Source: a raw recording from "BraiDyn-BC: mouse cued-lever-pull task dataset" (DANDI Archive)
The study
25 water-restricted, head-fixed mice learned over 15 sessions to pull a lever with the right forelimb within 1 s of a tone and hold it for water. The collection links cortex-wide activity to movement and to behavioural change during learning; rest and sensory stimulation were also recorded.

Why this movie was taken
It is one excerpt of many, not chosen for its content: training day 14, awake female VG1-GC#119 (VGluT1-Cre::Ai162, 174 days old). GCaMP6s in excitatory neurons reports population calcium, not single cells, through intact skull. Left panel: blue-excited fluorescence, fixed contrast. Right panel: blue minus violet dF/F (brighter = more active), -6.2% to +31.8%, against each pixel's 25th percentile in this clip; some blood-flow signal remains on vessels. Olfactory bulbs top, visual cortex bottom, left hemisphere left. 199 frames over 59.4 s, about 0.3 s apart, each averaging 9 raw frames, so fast events blur. Scale not recorded. Tones (0.2 s): 3.8, 39.7, 54.1 s (successful pulls), 27.6 s (missed). Water: 4.2, 40.6, 54.3 s. Pull bouts start at 4.0, 10.6, 13.9, 16.6, 19.3, 23.6, 28.9, 30.6, 34.4, 40.4, 46.9, 50.1, 54.2, 57.5 s; licking accompanies most.

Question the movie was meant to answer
Does activity across dorsal cortex change around tones, pulls, licks and water, and if so where and when?

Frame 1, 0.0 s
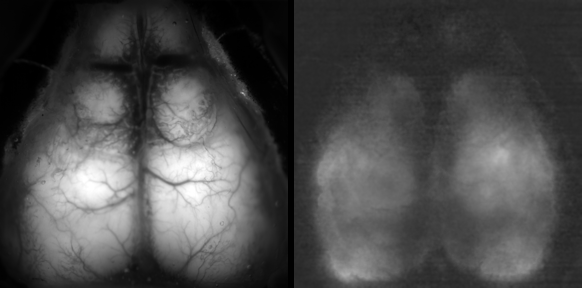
Excitatory neurons across the dorsal cortex of an awake, head-fixed mouse carry GCaMP6s here, so each pixel pools calcium from many cell bodies and much neuropil, seen through intact skull. The olfactory bulbs lie in front, then frontal and motor cortex, somatosensory cortex to the sides, retrosplenial cortex along the midline and visual cortex behind. Surface vessels and the midline sinus absorb light and appear as dark branches; the violet subtraction removes most, but not all, of their blood-volume signal. In other work, forelimb pulls and licking engage motor and somatosensory areas, and movement and arousal also raise activity widely. By day 14 the mouse has had long practice linking tone, right-forelimb pull and water, so the question is which areas rise with each, bearing in mind that the right limb is controlled mainly by the left hemisphere.

No tone or listed pull has occurred yet, but the cortex is not silent. Lateral and central sensorimotor cortex and the posterior visual margins sit moderately above their own low-activity baseline on both sides, with a focal peak in right sensorimotor cortex, while midline cortex and the bulbs stay near baseline. This is probably spontaneous activity, or the tail of unlisted earlier movement; one frame cannot distinguish them.

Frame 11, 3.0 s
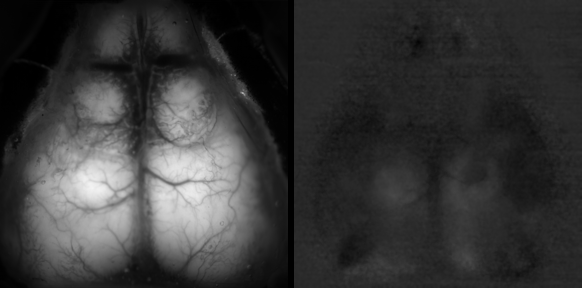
The cortex passes through a wave of movement-linked activity and then falls quiet, all before the first tone or listed pull. The load sensor registers strong body movement in the first two seconds (1.8 times the session average) and almost none in the next two (0.2), so posture, whisking or limb movement probably drives the wave. Excitatory neurons in central sensorimotor and posterior cortex keep climbing on both sides until 1.2–1.8 s, while frontal cortex and right lateral somatosensory cortex are already declining. The rest follows by 3.0 s, leaving much of the lateral cortex at or below baseline. Only weak activity remains in medial parietal areas and along the right medial cortex.

Both olfactory bulbs rise together by 0.6 s, peak near 1.8 s and are back near baseline by 2.7–3.0 s, slightly behind the cortex. VGluT1-expressing mitral and tufted cells there were probably driven by a bout of sniffing; in other work they follow the sniff rhythm even without odour [PMC7378796]. Breathing is not shown. The flash along the midline sinus and its branch at 0.9 s follows the vessels, so it is probably blood volume or slight brain movement rather than neurons. The coming tone thus meets a quiet cortex.

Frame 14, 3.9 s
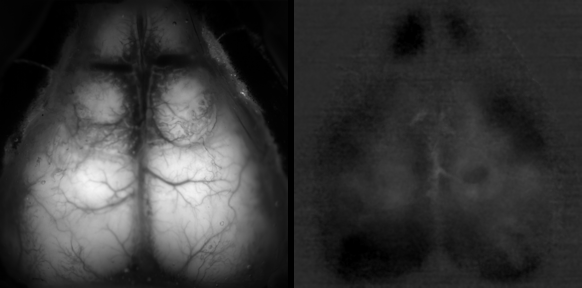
The cortex splits by region as the first tone arrives: excitatory neurons in the visual areas and olfactory bulbs become less active, while central sensorimotor cortex begins to stir. Both bulbs drop well below baseline by 3.6 s, the left more deeply, so mitral and tufted cells have probably lost the drive suspected earlier, perhaps because sniffing slowed. Posterior visual cortex dims progressively before the tone at 3.8 s, more widely on the left, so that decline cannot be a tone response.

By 3.9 s, central and medial sensorimotor cortex rises slightly on both sides, without clear left dominance, while right anterolateral cortex stays low. This could be early tone-related activity, movement preparation or the start of the pull at 4.0 s; 0.3 s averaging and the slow rise of GCaMP6s cannot separate them. The midline sinus and its right branch flash again, following the vessels as at 0.9 s, probably from slight brain movement or blood volume.

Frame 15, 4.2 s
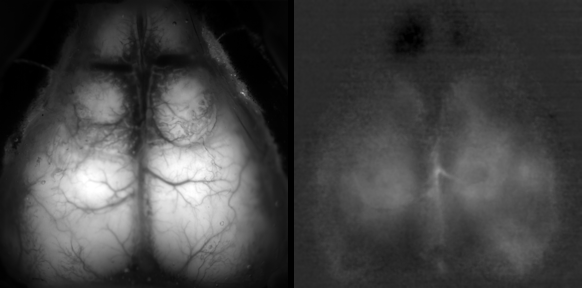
Excitatory neurons across both hemispheres are now recruited together as the mouse pulls, turning the faint stirring at 3.9 s into a broad sensorimotor rise within one 0.3 s step. Central sensorimotor cortex leads on both sides. Medial frontal cortex and a right lateral somatosensory patch join it, and right anterolateral cortex climbs out of its dip. An oval territory in right sensorimotor cortex that lagged at 3.9 s has largely caught up, though it stays slightly below its surround.

The left hemisphere, which mainly controls the pulling limb, does not clearly dominate. The pattern therefore probably combines the forelimb command and its sensory feedback with licking, posture and arousal. The tone may contribute, but water arrives only at about 4.2 s and is unlikely to have started the rise. Visual cortex recovers from its trough but its medial part stays low, and the bulbs remain suppressed, the left more deeply, so recruitment is not uniform. The sinus and its branch brighten further, again following vessels rather than cortical areas.

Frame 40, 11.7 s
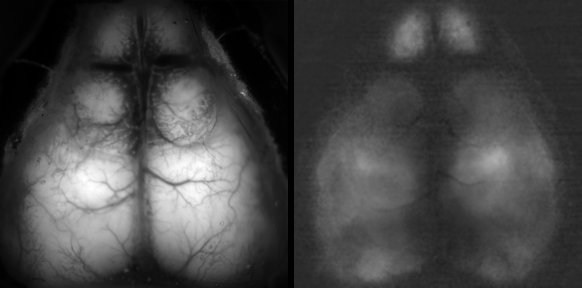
As the mouse pulls and drinks, excitatory neurons in anterolateral frontal and lateral somatosensory cortex join the activity on both sides within 0.6 s, peaking at 4.8 s, while medial frontal cortex behind the frontal pole stays lower. In other work, tongue and jaw areas lie in this lateral and anterolateral territory [PMC6859494], so licking, recorded from 4.2 to 7.7 s, probably drives much of it. Frontal activity holds while the pulling bout (to 7.3 s) and licking last. Central sensorimotor cortex then peaks at 7.8 s, most strongly on the right, frontal cortex fades by 8.4–8.7 s and by 9.3 s most of the cortex is quiet.

The bulbs, above baseline by 5.4 s, brighten strongly as the cortex falls silent and stay bright, so their drive here outlasts cortical recruitment, perhaps through renewed sniffing.

Just before the untoned 10.6 s pull, right anterolateral cortex dips, as before the first pull, and the sinus flashes again. By 11.7 s sensorimotor cortex is active on both sides, strongest on the right, ipsilateral to the pulling limb, suggesting posture or other body movement contributes. Frontal activity is weaker than after the water, consistent with licking that lasted only 0.6 s.

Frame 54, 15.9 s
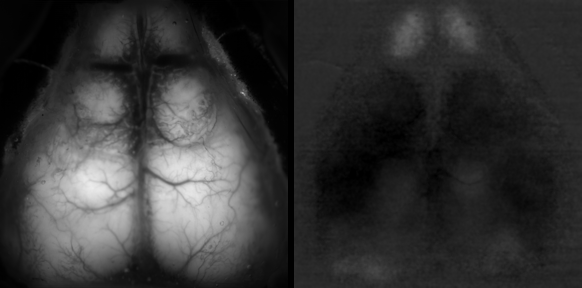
The cortex goes through a full cycle of quieting, recruitment and silence around the 13.9 s pull, which has no tone or water. Sensorimotor activity from the previous bout drains away by 13.2 s, while posterior visual patches persist longer. At 13.8 s visual cortex has fallen below baseline, right anterolateral cortex dips again and the bulbs are near baseline, while a weak focus persists in right central sensorimotor cortex. A similar combination preceded the first pull, so its recurrence without a tone links it to preparing or starting movement, perhaps with a change in sniffing. Residual blood-volume signal could deepen the dips.

By 14.4 s excitatory neurons are active across sensorimotor cortex on both sides, again peaking on the right, while medial posterior cortex stays low. This fades to lateral and medial parietal patches by 15.3 s, sooner than after the rewarded pull. Pulling and licking lasted only about 0.5 s here, against more than 3 s then, so the shorter movement probably explains the shorter state. By 15.9 s much of the cortex, especially left lateral somatosensory cortex, is below baseline, while the bulbs have rebounded.

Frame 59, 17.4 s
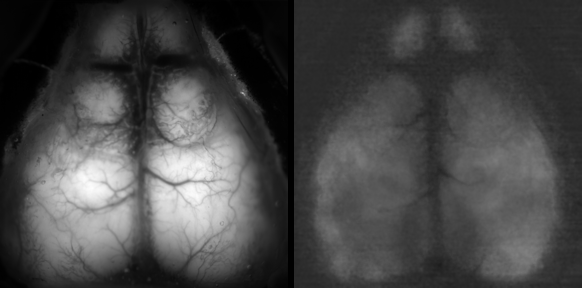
Excitatory neurons move from the deep quiet after the last bout into a broad, bilateral recruitment around the untoned, unrewarded 16.6 s pull. Lateral somatosensory cortex sinks further at 16.2 s, more on the left, then begins to recover by 16.5 s; averaging leaves open whether this precedes movement. By 16.8 s sensorimotor cortex is active on both sides, and at 17.1 s lateral somatosensory cortex peaks, probably carrying face, whisker or mouth feedback, since licking accompanies most bouts.

By 17.4 s activity has spread backward into visual cortex, most strongly on the right, while medial posterior cortex lags. No visual stimulus is listed, so movement-linked arousal is a likely cause. The pre-pull low now spans both hemispheres, weakening the idea that a right anterolateral dip specifically marks preparation.

The bulbs fade by 16.5 s and partly recover by 17.4 s, again consistent with changing sniffing. The midline vessels flash at 16.8 s, probably from brain movement or blood volume.

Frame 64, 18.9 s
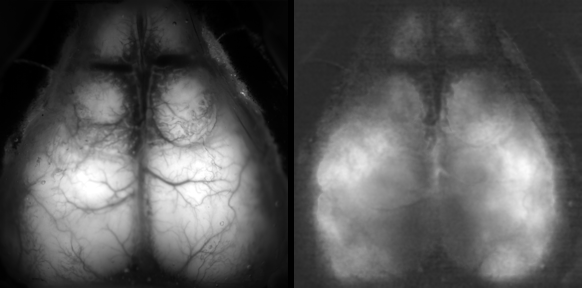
Excitatory neurons build into the strongest lateral sensorimotor recruitment so far, starting as one pull bout ends (17.9 s) and growing before the next at 19.3 s. Activity rises broadly at 17.7 s, then concentrates by 18.0 s in posterolateral cortex on both sides and a small right parietal patch. From 18.6 s it moves forward into anterolateral and lateral somatosensory cortex. By 18.9 s both sides are strongly active, the right more extensively, while the right oval territory lags and medial posterior cortex dims.

No tone, water or lick contact is listed between 17.1 and 19.3 s, while body movement is the highest of the clip (2.4 times the session average over 18–20 s). The surge therefore probably reflects whisking, facial or postural movement before the lever moves, perhaps with pull preparation. A high state before this pull further weakens the idea that a cortical dip marks preparation.

The bulbs strengthen until 18.0–18.3 s, then fall sharply at 18.6 s as lateral cortex climbs. Bulb decline has now preceded several pulls, perhaps because breathing changes as movement begins. The midline sinus flash again follows the vessels.

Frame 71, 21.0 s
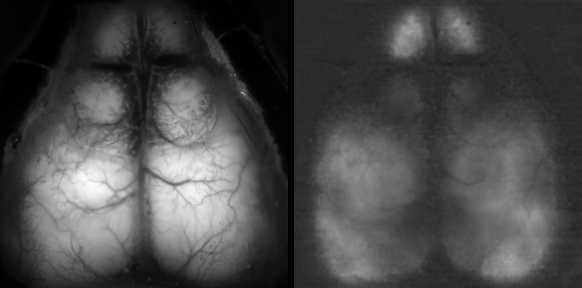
Excitatory neurons in lateral somatosensory cortex reach their strongest activity so far at 19.5 s, as the untoned, unrewarded 19.3 s pull begins, partly at the display limit. The left, which trailed in extent, now slightly exceeds the right and fades more slowly. A separate right frontal-motor focus rises with them, while medial posterior cortex stays low. The peak lies on both sides behind the tongue and jaw territory, toward the whisker area [PMC6859494]. Lick contact lasts only from 19.4 to 19.6 s and the surge began earlier, so face or whisker feedback and vigorous body movement probably matter more than licking. The signal also shrinks while the bout continues to 20.6 s, so the pull alone does not set it, though the small left excess could include the right forelimb.

The right oval territory fills in late, blending with its medial surround by 19.8 s as the lateral peak begins to shrink. It may represent a body part engaged later, perhaps a limb. Frontal cortex then fades almost to baseline by 21.0 s, leaving modest sensorimotor and posterolateral visual activity; slow GCaMP6s decay may prolong this tail.

The bulbs recover at 19.2 s, while lateral cortex is still climbing, and brighten further as it falls. Bulb and cortical activity are therefore not simply opposed; renewed sniffing could explain the bulb rise.

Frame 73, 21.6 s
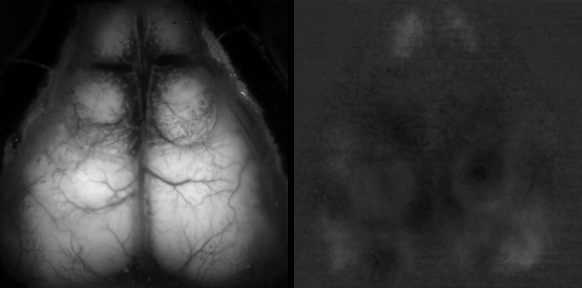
The cortex drops out of its movement-related state into near silence within 0.6 s, about a second after the 19.3–20.6 s pull bout ends. Excitatory neurons on both sides probably reduce their firing almost together, since the residual sensorimotor signal more than halves by 21.3 s and is nearly gone by 21.6 s, quick for GCaMP6s. Posterolateral visual cortex fades last, more slowly on the right.

The right oval territory, late to join the last bout, now falls deepest: its core is already dimmer at 21.3 s and sits below baseline by 21.6 s, inside a weakly active rim. The mirror territory on the left dips only slightly, so this may be a body-part zone with its own drive, though residual blood-volume signal could deepen it.

The bulbs fade alongside the cortex, the right further, perhaps as sniffing subsides. With the next listed pull two seconds away, this weakens the idea that bulb decline specifically announces movement.

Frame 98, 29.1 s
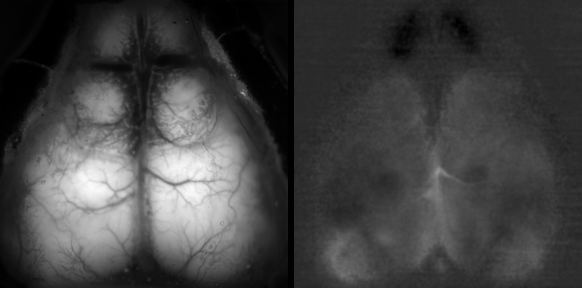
The cortex completes a movement cycle around the untoned 23.6 s pull, then meets the missed tone with a split response. At 24.0 s excitatory neurons are active across frontal and lateral sensorimotor cortex on both sides. By 25.2 s activity has shifted to central sensorimotor and posterolateral visual cortex and the bulbs have rebounded, probably through limb feedback, arousal and sniffing; by 26.7 s most of the cortex is silent.

At 27.6 s, the time of the tone, medial posterior cortex, probably retrosplenial, rises by about 6% on both sides in one step, and frontal cortex rises with it to about 5% by 27.9 s. Body movement is minimal (0.1 of the session average) and no lick is listed, so a tone response or attention is possible here, though frontal cortex had stirred slightly from 27.0 s. The bulbs and right visual cortex were already low before the tone; left visual cortex falls only after it. All this fades by 28.5 s. The pull comes at 28.9 s, outside the 1 s window, with weak, broad recruitment by 29.1 s, strongest in left visual cortex; the sinus flash again follows vessels.

The left partner of the right oval now dips too: both are low at 22.8 and 27.9 s, suggesting paired body-part zones, possibly limb.

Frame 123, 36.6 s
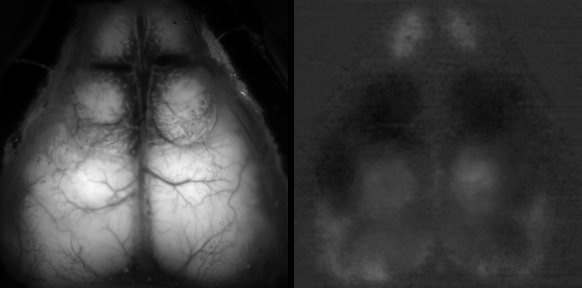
Excitatory neurons run through two more untoned, unrewarded cycles, and frontal cortex leaves the active state before posterior cortex in both. By 30.3 s, after the late 28.9 s pull and just before the 30.6 s bout, frontal, sensorimotor and posterolateral areas are active on both sides. By 31.5 s frontal cortex is below baseline while parietal and visual areas stay raised. The order reverses at 33.0 s: posterior cortex sinks deeply as a weak anterolateral frontal pair emerges, strengthening by 33.6 s without any listed pull or lick and with little body movement, so it may reflect preparation or unrecorded orofacial movement. The next broad rise, around the 34.4 s pull, ends frontal-first again by 36.6 s.

The paired central ovals swing most clearly: among the deepest lows at 34.2 s, they stand out as islands with the posterior margins at 36.6 s, stronger on the right. This late, bilateral rise supports limb somatosensory zones, perhaps driven by posture after the pull, though slower decay could contribute.

The bulbs climb to a strong peak at 31.5 s, as frontal cortex has already faded, but are suppressed at 34.2 s, so no single bulb state precedes pulling; changing sniffing remains the likely cause.

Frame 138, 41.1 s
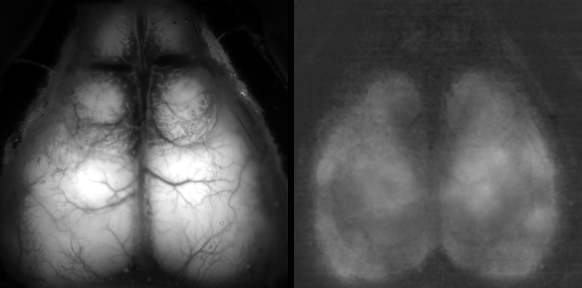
Excitatory neurons in frontal cortex fire two brief, bilateral bursts while most of the cortex is quiet, before joining a broad recruitment around the rewarded pull. At 37.8 s anterolateral frontal cortex jumps to about 15% above baseline in one 0.3 s step, its strongest signal so far, halves by 38.1 s and is mostly gone by 38.4 s. A weaker burst at 39.0 s reaches more medially and is stronger on the right. The territory overlaps tongue-jaw motor cortex, where stimulation opens the jaw in other work [PMC6859494]. Yet no lick contact or pull is listed and body movement is low, so these are probably jaw or tongue movements that missed the sensor, or motor preparation. By 39.6 s the frontal signal is gone, leaving weak retrosplenial activity along the midline. The deeply low ovals, if limb zones, would fit still limbs.

The tone at 39.7 s brings no clear rise by 40.2 s, and much of the cortex dims further. Low visual cortex and bulbs precede the tone, weakening the idea that the missed tone caused the similar pattern at 27.9 s.

By 41.1 s, after the 40.4 s pull and water, sensorimotor, frontal and visual areas are active, strongest in right central cortex, and the bulbs are back near baseline. Movement, feedback and drinking probably combine here. The stirring at 3.9 s now looks more movement-linked than tone-evoked.

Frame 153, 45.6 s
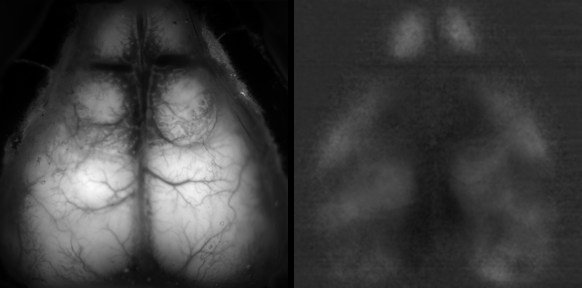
Excitatory neurons hold a prolonged sensorimotor state that lasts as long as the mouse keeps pulling and licking, a rewarded bout recorded from 40.4 to 44.2 s and the longest of the clip so far. Activity concentrates in the paired central ovals by 41.4–42.0 s, about 24% on the right against 16% on the left, although the pulling limb is the right one, as medial posterior cortex dims. A small focus marks the anterolateral edge of each oval, perhaps a separate limb zone. The left matches the right by 43.2 s, and at 44.1 s activity broadens again into lateral and anterolateral cortex. Pulling, drinking and posture probably sustain it together, with limb feedback in the ovals.

The state collapses within about a second of the last pull and lick: by 45.0 s medial frontal and retrosplenial cortex are low, and by 45.6 s mainly anterolateral strips, faint ovals and a right visual patch remain. The strips follow the tongue and jaw territory and outlast the last lick contact by more than a second, so swallowing, unrecorded jaw movement or slow GCaMP6s decay could sustain them.

The bulbs rise from about 41.4 s while the cortex is active and stay bright as it quiets, so bulb rebound need not await cortical silence; sniffing may accompany drinking. The sinus flash at 43.2–44.1 s again follows vessels.

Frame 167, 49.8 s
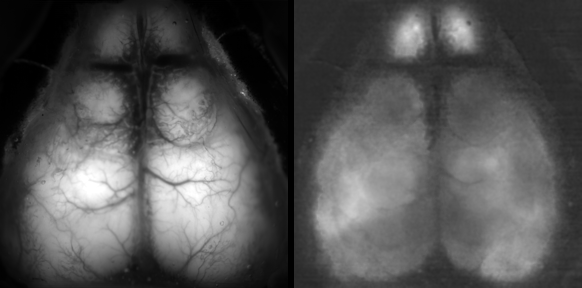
Excitatory neurons complete another untoned movement cycle, then enter a second, differently organised surge just before the next pull. After near silence at 46.2 s, recruitment is broad but weak by 47.1 s, just after the 46.9 s pull, and by 47.7 s includes anterolateral frontal and lateral sensorimotor cortex. Activity gathers in the paired central ovals by 49.2 s, with the small focus beside the right oval brightest, as frontal cortex eases after pulling (to 48.4 s) and licking (to 49.0 s) end, and medial posterior cortex stays low. This repeats the shift seen after earlier pulls, consistent with later limb or postural feedback.

By 49.8 s, left posterolateral somatosensory cortex surges and visual and medial posterior areas fill in on both sides, while the bulbs brighten strongly. No lick is listed now. The left focus probably includes whisker cortex; in other work whisking and sniffing are coupled [PMC4887653], so exploratory arousal could drive both. With the next pull at 50.1 s, bulbs can clearly be high just before movement. The sinus and its right branch flash bright, then turn dark by 49.2 s, supporting a vascular or motion origin.

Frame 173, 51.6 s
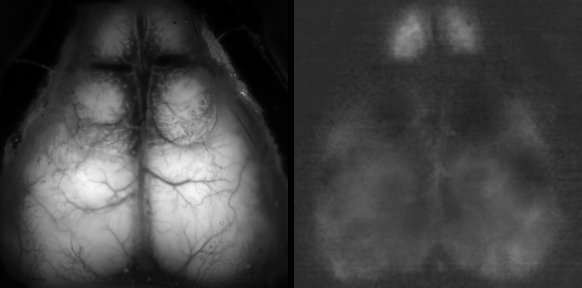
Excitatory neurons peak in left posterolateral somatosensory cortex just as the untoned 50.1 s pull begins, then activity declines across the hemispheres instead of building a separate pull response. Most of this surge therefore preceded the lever movement, and probably reflects whisking or body movement that led into the pull. Right posterolateral cortex rises with the left but less strongly, and holds its level to 50.7 s, standing out as the left fades. The suspected whisker drive is thus probably bilateral, larger on the left and longer on the right.

Frontal cortex again leaves first: it fades by 50.4 s and is at baseline by 51.0 s, slightly below on the right, while the central ovals and posterolateral areas persist. By 51.6 s only weak parietal and visual activity and faint anterolateral strips remain. No lick has been recorded since 49.0 s, so the strips need not mean licking; jaw movement that missed the sensor is possible. The state ends far sooner than after the 40.4 s pull, but this pull was momentary, without licking or water.

The bulbs reach their highest level so far at 50.4 s and lose almost half of it by 51.6 s, yet remain clearly bright, so sniffing probably outlasts the cortical surge.

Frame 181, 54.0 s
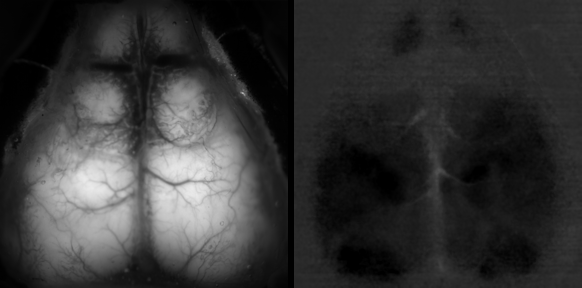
Excitatory neurons fall region by region into one of the deepest quiet states of the clip, just before the last tone. Visual cortex leads: its left margin dims by 51.9 s, and patches on both sides are far below baseline by 52.5 s. Posterolateral somatosensory cortex, stronger on the right, and a small right frontal-motor focus stay weakly active until about 52.8 s, perhaps from residual whisking, since no lick is recorded. The paired ovals darken from 52.8 s, and by 53.7 s lateral cortex has sunk on both sides. Body movement falls to 0.2 of the session average over 52–54 s, so if the ovals are limb zones, this fits stilled limbs.

The bulbs lose most of their signal by 52.5 s and dip below baseline by 53.4 s, so sniffing probably subsides as visual drive or arousal falls.

At 54.0 s the lows are only slightly shallower, with no clear preparatory rise. In other work, motor cortex is also suppressed and body movement falls before self-initiated lever pulls [PMC9671502]. Low visual cortex and bulbs again precede a tone, further weakening a tone-evoked explanation for the 27.9 s pattern; all four tones of the clip come in still periods. The brighter midline vessels probably carry residual blood-volume signal.

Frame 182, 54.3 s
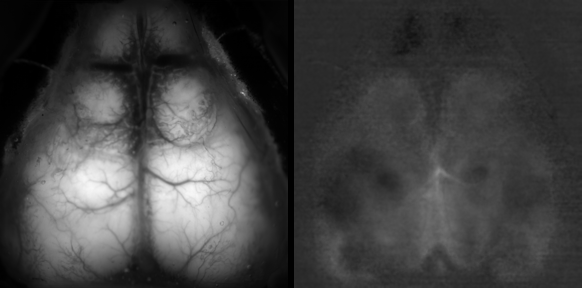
Excitatory neurons across both hemispheres climb out of the deep quiet together within one 0.3 s step, as the tone (54.1 s) and the rewarded pull (54.2 s) arrive. Frontal cortex rises on both sides and visual cortex recovers sharply. Medial posterior cortex becomes the most active region, in a band wider than the sinus, so retrosplenial neurons probably contribute alongside the vessel signal. The paired ovals and left lateral somatosensory cortex rise too, but remain the lowest cortical areas.

If the ovals are limb zones, the initial rise is unlikely to be mainly limb feedback; a brain-wide arousal signal, the tone or the motor command are better candidates, but they fall too close together to separate. Medial posterior cortex also rose at the missed 27.6 s tone, when no pull followed at once, so a tone or alerting component remains possible. Water at 54.3 s is probably too late to have started it. The left hemisphere again does not dominate, despite the right-forelimb pull.

The bulbs stay slightly below baseline, almost unchanged, so they do not join this first cortical step.

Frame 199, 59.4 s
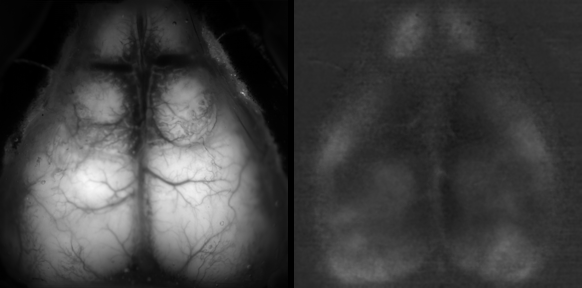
Excitatory neurons turn the broad rise at the rewarded pull into strong sensorimotor recruitment, fall nearly silent, then run a weaker cycle around the untoned 57.5 s pull. By 55.2 s anterolateral frontal, sensorimotor and posterolateral visual cortex are active on both sides. The paired ovals have gone from lowest to among the most active areas, fitting delayed limb feedback. Medial posterior cortex loses its lead and dims further by 56.1 s.

By 57.0 s mainly anterolateral strips survive, over a second after the last lick contact, so unrecorded jaw movement, swallowing or slow decay may hold them. This rewarded state ends sooner than the one after 40.4 s, as do its pulling and licking (1.7 s against 3.8 s), so movement duration, rather than water alone, probably sets its length. Sensorimotor cortex rises again by 57.6 s while visual cortex is below baseline; by 59.4 s frontal cortex has faded, leaving the strips and raised visual areas.

The bulbs peak near 56.7 s, after the cortex, and brighten again by 59.1 s, probably with sniffing. Across the clip, broad bilateral activity follows movement more reliably than tones: it tracks the load sensor closely, while pulling, licking and arousal remain entangled.

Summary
Excitatory neurons across dorsal cortex repeatedly moved between near silence and broad, bilateral activity as the mouse moved, pulled and licked. Around the rewarded pull at 4.0 s, sensorimotor cortex rose within one 0.3 s step (4.2 s), and anterolateral frontal and lateral somatosensory cortex joined by 4.8 s, probably with licking. Similar cycles followed without tone or water. The strongest lateral recruitment, at 19.5 s, came with the clip's strongest body movement.

Frontal cortex often faded first, while the paired central ovals, probably limb somatosensory zones, and posterolateral areas persisted (31.5, 36.6, 51.0 s). Quiet states followed at 15.9, 21.6 and 53.7 s. Active states lasted about as long as the movement: long after the 4.0 and 40.4 s pulls (bouts of 3.3 and 3.8 s), shorter after 54.2 s (1.7 s). Twice, at 37.8 and 39.0 s, anterolateral frontal cortex burst briefly on both sides while the rest stayed quiet.

The olfactory bulbs tended to follow the cortex by about 0.6 s, but loosely: bright over silent cortex at 15.9 s and alongside active cortex at 49.8 s, probably reflecting sniffing. At the end, anterolateral strips, raised visual areas and the bulbs remained active.

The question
The movie answers partly. Activity clearly changes around pulls and licking: sensorimotor and frontal cortex rise on both sides near pull onset (4.2, 14.4, 41.1, 55.2 s), and central or posterior areas often outlast frontal cortex. Lateral and posterolateral activity tracks the load sensor closely (correlation about 0.8 in 2 s averages). The left hemisphere, controlling the pulling limb, does not consistently dominate.

No consistent tone response is established. The 39.7 s tone brought no clear rise by 40.2 s. The missed tone at 27.6 s, with the mouse still, coincided with a small medial posterior and frontal rise, one case only; frontal cortex also rose without a tone (33.6, 37.8 s). Any effect of water cannot be isolated, because rewarded bouts also had the longest pulling and licking. All four tones came in still periods, so low visual cortex and bulbs before them are part of that state. Four tones, three rewards, 0.3 s averaging and slow GCaMP6s cannot separate these causes.

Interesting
1. The paired ovals are often deeply low before pulls and active late (34.2 and 36.6 s; 54.3 and 55.2 s), and the right can fall further than the left (21.6 s). They may be limb zones following feedback or posture. I am moderately sure of the timing, less of the identity. Touching each paw would map them; limb video would test the timing.

2. The bulbs lag the cortex by about 0.6 s (correlation 0.7), as in two other recordings of this mouse, yet can be high or low before pulls. Sniffing that accompanies movement and arousal probably drives mitral and tufted cells. I am fairly confident of the loose coupling, unsure of the cause. A nasal airflow sensor, with naris block, would test it.

3. The frontal bursts at 37.8 and 39.0 s came without a recorded lick, pull or much body movement. They may be jaw or tongue movements that missed the sensor, or preparation; the area overlaps tongue-jaw motor cortex [PMC6859494]. I am confident of the bursts, not of their meaning. Jaw video would test it.

4. Left posterolateral somatosensory cortex surged before the 50.1 s pull (49.8 s), with a weaker, longer right response. This could reflect unequal whisking or an orienting movement leading into the pull. My confidence is low, from one event. Whisker video across many pulls, plus whisker-deflection maps, would test it.

